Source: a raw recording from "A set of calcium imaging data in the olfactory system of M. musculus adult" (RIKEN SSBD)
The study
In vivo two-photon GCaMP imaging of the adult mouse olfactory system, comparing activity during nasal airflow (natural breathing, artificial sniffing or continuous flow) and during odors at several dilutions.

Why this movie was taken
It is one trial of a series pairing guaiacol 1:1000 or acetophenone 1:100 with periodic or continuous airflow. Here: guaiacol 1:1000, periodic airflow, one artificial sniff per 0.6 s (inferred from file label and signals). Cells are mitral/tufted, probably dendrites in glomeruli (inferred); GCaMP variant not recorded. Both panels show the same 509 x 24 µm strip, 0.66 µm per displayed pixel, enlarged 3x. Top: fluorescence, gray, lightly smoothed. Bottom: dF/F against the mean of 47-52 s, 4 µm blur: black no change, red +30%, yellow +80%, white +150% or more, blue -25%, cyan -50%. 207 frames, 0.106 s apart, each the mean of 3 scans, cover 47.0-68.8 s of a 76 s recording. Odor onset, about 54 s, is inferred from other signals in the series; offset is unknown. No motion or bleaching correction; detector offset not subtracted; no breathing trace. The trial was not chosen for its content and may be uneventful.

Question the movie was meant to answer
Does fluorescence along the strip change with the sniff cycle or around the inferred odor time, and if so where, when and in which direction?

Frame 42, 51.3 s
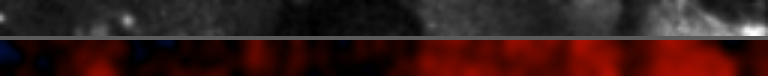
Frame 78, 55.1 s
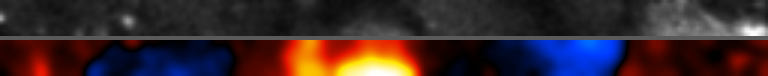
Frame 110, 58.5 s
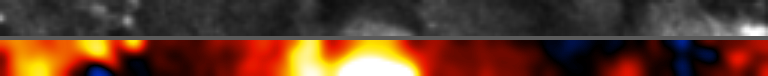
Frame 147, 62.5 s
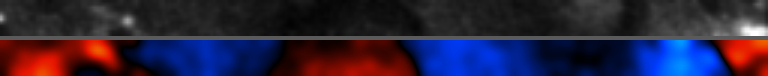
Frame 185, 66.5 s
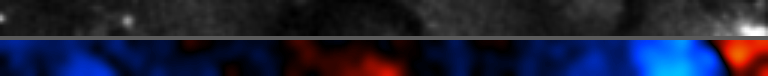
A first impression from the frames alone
Odor splits the larger group into two units: one loses its peaks at the first odor sniff and rebounds at odor end. Seen: before odor both parts rise together. By 55.0-55.1 s the part facing the first domain is about 15-30% down with a curved, glomerulus-like edge, while the other part is near baseline. At 61.9 s it is above its mean while the other part is still below. Inference: two glomeruli share airflow phase but receive opposite changes at odor onset and offset. The rapid onset and the rebound fit either lost sensory input or lateral/presynaptic inhibition. The reversal argues against bleaching or permanent defocus.

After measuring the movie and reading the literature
One smell quiets one of two neighbouring glomeruli
Two adjoining patches in one mouse's smell centre pulse together with clean air, but in both trials that gave guaiacol with sniff-like airflow one patch abruptly lost about a third of its signal on the first smell sniff, partly recovered, and stayed brighter than normal for about two seconds after the smell, while its neighbour changed little.

What cannot be tested comes first: there is no sensory-input signal, no valve-only trial and no flow trace, so the cause of this event stays inferred, and all six trials appear to come from one field in one animal.

In the bulb, each glomerulus collects mitral and tufted dendrites driven by one receptor type. Before odor, parts A and B of the larger group rise together with each artificial sniff. On the first guaiacol sniff B's mean falls to 0.65 and A's to 0.97; 65 overlapping sham windows before odor keep B within 0.92-1.05. The change steps at their border. The guaiacol/periodic replicate repeats the pattern (2 of 2), and acetophenone separates the parts outright, exciting A and lowering B in 3 of 3. Two glomeruli is the natural reading.

B's loss on the first odor sniff holds in 6 of 6 trials. Selectivity does not: under continuous flow guaiacol dips A and B together, and in movie 63 A falls a little too. In the main movie B recovers to 0.88 with a rhythm 0.41 of normal, then stands at 1.15 for about two seconds after odor, mostly through raised troughs. Overshoot followed guaiacol in 3 of 3 and acetophenone in 0 of 3.

The 'opposite changes' reading fails. A scarcely changes at odor end, and its low value at 61.9 s is a sniff trough.

I infer selective interglomerular inhibition, with a slow guaiacol excitation unmasked at offset. Sustained loss in B begins one to four frames after the earliest excitation in 6 of 6, but sampling is 0.1 s, and in movie 58 B begins to sink before A rises, so A need not be the inhibitor. The slow excitation is seen during odor in only one continuous trial, where some spill from the bright neighbour is possible. Reduced sensory input, true rebound and valve-related airflow remain open.

Processing does not explain it: shifts larger than the measured motion cannot give the loss, B's texture is preserved at 0.96-0.97, and floor subtraction changes nothing material. Averaging limits timing only, and the excerpt hides the final recovery.

The nearest paper opened, PMC11908152, already reports suppressed mitral/tufted glomeruli among excited ones, with an inhibitory model. What is left is one glomerulus's time course and a possible airflow-mode sign change: guaiacol only, one continuous trial, absent in acetophenone, and probably plotted in the unopened source paper. It is a reliable new case of a known kind.

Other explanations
1. Guaiacol and acetophenone directly reduce B's sensory input (receptor inhibition or antagonism). For: rapid loss and smaller sniff amplitude; not excluded, since inputs were not imaged. Against: guaiacol finally raises B under continuous flow (1 trial), and in that trial A and B share the dip. 25 %.
2. Post-inhibitory rebound at odor end. For: timing in 2 of 2. Against: acetophenone loss has no overshoot (0 of 3), and in 62 B is high before odor ends. 35 % for the offset phase.
3. Altered airflow at the valve switch. For: the shared first dip in 62, and B falls with both odors. Against: in the main movie A keeps its sniff amplitude (0.0315 to 0.0264) while B falls to 0.41. No flow trace or blank-valve trial was available, so untested. 12 %, perhaps contributory.
4. Motion, defocus or spill. Real drift exists in domain D and its patch (D texture 0.81 after odor), but B texture stays at 0.90-0.98 in all six movies and lateral shifts are too small. Spill from D cannot explain the overshoot in 64 and 63, where D falls after odor. 3 % for the onset loss, about 8 % for the overshoot.
5. Bleaching, saturation, repeated frames: not supported; the change is stepwise and reverses, and no duplicate frames were found in 64 and 63.

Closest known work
Nearest opened: PMC11908152 (passages). Same: mitral/tufted glomeruli in mouse bulb, subsets suppressed by odor beside excited ones, attributed by a model to inter- and intraglomerular inhibition. Differs: awake, concentration series; no artificial airflow comparison or sniff-by-sniff loss and offset elevation in the passages read. Left as new: only the time course in one glomerulus and its dependence on odor and airflow mode.
PMC6597857 (passages): artificial inhalation; odor suppression detectable mainly with high baseline; cell bodies.
PMC13116878 (passages): airflow contributes to basal glomerular activity, permitting graded decreases.
PMC7335155 (passages): antagonism in sensory neurons; bears on rival 1.
PMC7378796 (passages): sniff-locked input and output calcium.
Economo et al. 2016, PMC6474342: not openable, cited in PMC11908152 for selective inhibition among glomeruli. Iwata et al. 2017: not opened.

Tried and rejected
Rejected: opposite changes of A and B in guaiacol/periodic; A still low at 61.9 s after sniff matching; lateral motion for onset loss; gross defocus of B (texture); floor offset. Not testable: sensory input, cause of inhibition, valve-only control, axial shift, recovery after 68.8 s. D was not used as a post-odor reference because it drifts. Ten searches did not return the source paper or a report of an airflow-mode sign change; that is not proof of absence. Correction to my first draft: the statement that B loses 'about half' applies to single template-matched frames; the first-sniff mean loss is about 35 %.

